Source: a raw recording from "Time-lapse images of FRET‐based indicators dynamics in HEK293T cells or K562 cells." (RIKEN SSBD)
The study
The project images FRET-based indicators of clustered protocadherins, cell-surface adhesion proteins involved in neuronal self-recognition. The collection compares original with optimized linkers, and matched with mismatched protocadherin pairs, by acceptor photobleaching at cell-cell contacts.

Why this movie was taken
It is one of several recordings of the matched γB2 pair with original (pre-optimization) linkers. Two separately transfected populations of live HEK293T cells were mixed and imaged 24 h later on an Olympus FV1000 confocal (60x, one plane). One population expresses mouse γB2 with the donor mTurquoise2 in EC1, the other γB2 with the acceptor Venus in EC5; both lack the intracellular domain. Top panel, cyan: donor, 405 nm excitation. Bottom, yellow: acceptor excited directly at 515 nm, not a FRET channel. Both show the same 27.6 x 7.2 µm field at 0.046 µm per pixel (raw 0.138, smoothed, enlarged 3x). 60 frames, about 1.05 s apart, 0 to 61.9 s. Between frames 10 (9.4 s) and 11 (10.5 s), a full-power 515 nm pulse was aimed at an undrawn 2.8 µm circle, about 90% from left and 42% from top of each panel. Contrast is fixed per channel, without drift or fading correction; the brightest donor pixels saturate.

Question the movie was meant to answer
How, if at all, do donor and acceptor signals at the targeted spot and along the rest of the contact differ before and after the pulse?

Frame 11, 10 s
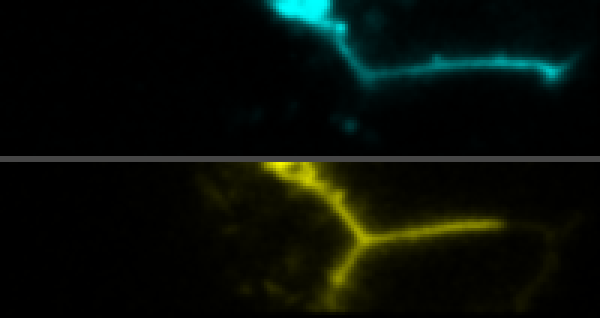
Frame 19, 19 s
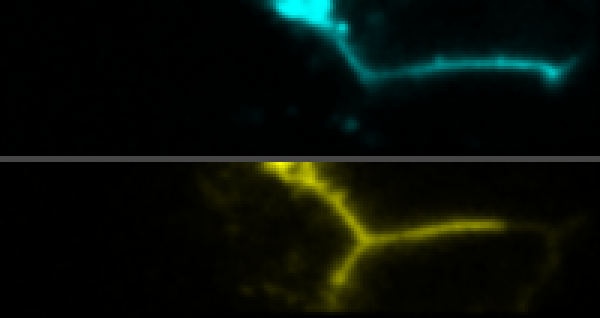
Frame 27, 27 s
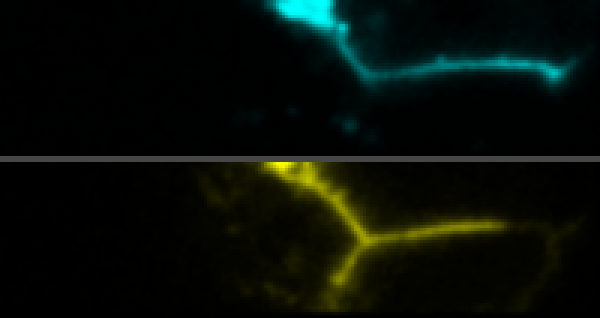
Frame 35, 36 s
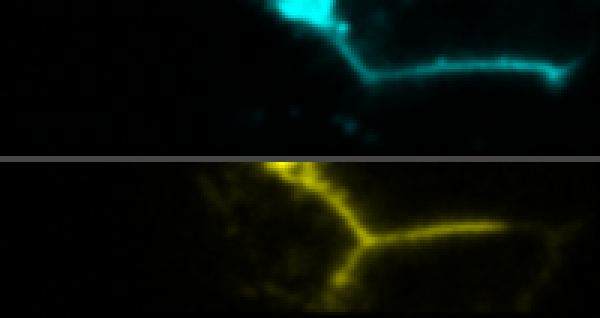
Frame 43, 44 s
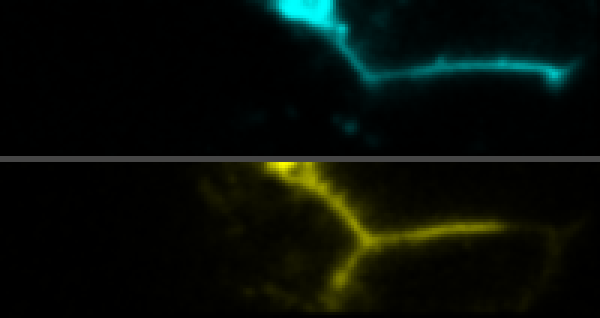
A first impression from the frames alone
Venus γB2 without its intracellular domain hardly exchanges along the contact for about 52 s. Seen: the Venus edge stays abrupt and keeps its place relative to the junction to the last frame. The notes measured only slight softening, roughly 0.002 µm²/s, and no extra dimming of the bright side. Known: free membrane proteins usually move much faster. Inference: the ectodomains alone, through trans and cis binding, may be enough to lock the protein in place. Crowding, membrane folding or tethering remain possible, because the movie has no non-binding control.

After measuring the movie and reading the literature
Tailless protocadherin barely moves along a cell contact
In all six cell contacts examined, most of a fluorescent protocadherin lacking its inner tail failed to move into a bleached stretch within about 50 seconds, although what holds it in place was not tested.

Clustered protocadherins hold cells together through their outer part. Here γB2 lacks its intracellular domain. Bleaching Venus in a small circle of the contact incidentally asks whether protein from the bright neighbouring stretch moves in.

The tests that would show why it moves or stays cannot be run: no mismatched pair, interface mutant, unrelated protein or usable free membrane is available. The cause is therefore untested.

In the main movie hardly any returns. Corrected for fading, the bleached stretch goes from 0.095 to 0.113 of its earlier brightness, 2% recovery. The edge widens from a sigma of 0.37 to 0.55 µm, an apparent diffusion of 0.0017-0.0018 µm²/s. Three other edges give negative values, so contact movement limits this method to about that size. Diffusing the first profile at 0.12 µm²/s would have filled the gap to about 0.4 instead of 0.11-0.12. The bright side fades like distant contacts, and the donor stays about 20% brighter.

In 6 of 6 matched contacts, from three dates, the gap persists and at least about 82% of the bleached signal does not return. Only 4 of 6 stay at 7% recovery or less. Two, other3 and other6, recover 16-18%, and other7 softens visibly, with an apparent D of 0.010. So slow exchange of most of the protein is general in this sample; near-complete immobility is not. Smoothing and a single optical plane could not create a lasting edge, though haze or reversible Venus darkening could mimic the small recovery.

What follows directly is that the intracellular domain is not required for slow exchange of matched γB2. That ectodomain binding causes it is inferred. Electron tomography supports this: γB4 without this domain forms an ordered zigzag in HEK293 contacts. LI-cadherin, unanchored but bound in trans, still moves at 0.12 µm²/s in transfected contacts, so slow movement is not inevitable there. Against a general rule, tailless E-cadherin is not specifically immobilized. Crowding, tethering or crosslinking by the pulse remain possible. Bleaching a mismatched pair and cis- and trans-interface mutants in the same way would decide.

The source paper uses these bleaches for FRET efficiency. Its Fig. 2d plots Venus over time in the bleached region, so lack of recovery is probably visible, but a term search found no comment on mobility. The nearest paper opened is the γB4 tomography, PMC11830823. What remains new, in a limited search, is a live-cell estimate of exchange in six contacts. Given the lattice literature, slow exchange is expected, so I score it modestly.

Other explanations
1. Trans binding with slow unbinding, no cis array (about 20%). Would also slow exchange; against, LI-cadherin stays mobile. Not separable here.
2. Crowding, narrow cleft, membrane fences, folds or tethering by endogenous partners (about 15%). For: non-specific immobile pools exist. Against: those were about 26-31%, in another cell type; no control here.
3. Crosslinking by the full-power pulse (about 5%). For: only the pulsed stretch is measured. Against: a weaker-bleach control in PMC4728362 gave similar results, but for other proteins and another instrument.
4. Imaging artefact (under 5%). One confocal plane, no projection. Smoothing and frame averaging can blur an edge but cannot keep it sharp; edges move with the cell. Out-of-focus haze can raise the apparent recovery, so fast pools are uncertain. Display scaling and 8-bit clipping do not affect the main arch.
5. Emptied reservoir: rejected for the main movie, where a bright arch touches the edge and fades like distant contacts.
6. Reversible Venus darkening could explain the first-seconds rise in the gap without any movement; not tested.

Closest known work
Nearest: PMC11830823 (opened, passages read): γB4 without its intracellular domain forms a stable ordered zigzag at HEK293 contacts. Same: clustered γB protocadherin, same deletion, contacts of transfected HEK cells. Differs: γB4, electron tomography; no lateral exchange found in a term search. Left as new: a live-cell estimate of exchange for γB2ΔICD in six contacts.
PMC3478510 (opened): LI-cadherin FRAP in transfected HEK/CHO cells, D 0.12 in contacts, 0.42 free. Same: cadherin-family exchange without cytoplasmic anchoring. Differs: other protein, mobile.
PMC4728362 (opened): E-cadherin FRAP; deleting the tail lowers the immobile fraction to that of a non-binding mutant. Same: tail deletion and FRAP. Differs: opposite dependence on the tail.
PMC8901172 (opened, passages): proposed zipper lattice, citing Brasch 2019. Same: predicts slow exchange. Differs: no mobility data found in passages searched.
PMC10544333, PMC4660814 (opened, FRAP terms): no match.

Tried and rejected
- Free membrane as an internal control: the thin Venus leg lies mostly outside the circle; inside it overlaps contact signal, so no free-membrane D. The tip refills from 6 to about 11 units, near the leg's level: a small mobile pool or reversible darkening.
- Whole-frame donor registration failed in other2 and drifted in other4; local ridges were used. other4, first judged by eye, was then measured, but the cell moves along the contact, so its D of -0.0015 is not usable and a bright vertex enters the far end of the gap.
- My first statement that nearly all is immobile was narrowed: fading correction revealed 16-18% recovery in other3 and other6.
- other3's left edge gains signal just inside the gap (0.39 to 0.61), against a fixed edge; its bleached zone also overlies a bright sheet of the same cell. Its two edges disagree in D (0.0014 and -0.0001).
- other7's D of 0.010 is not accepted as pure diffusion: loss outside and gain inside are only roughly balanced.
- other2's donor falls from 1.13 to 1.03 and other7's from 1.41 to 1.28, which may mean fading, drift or returning acceptor.

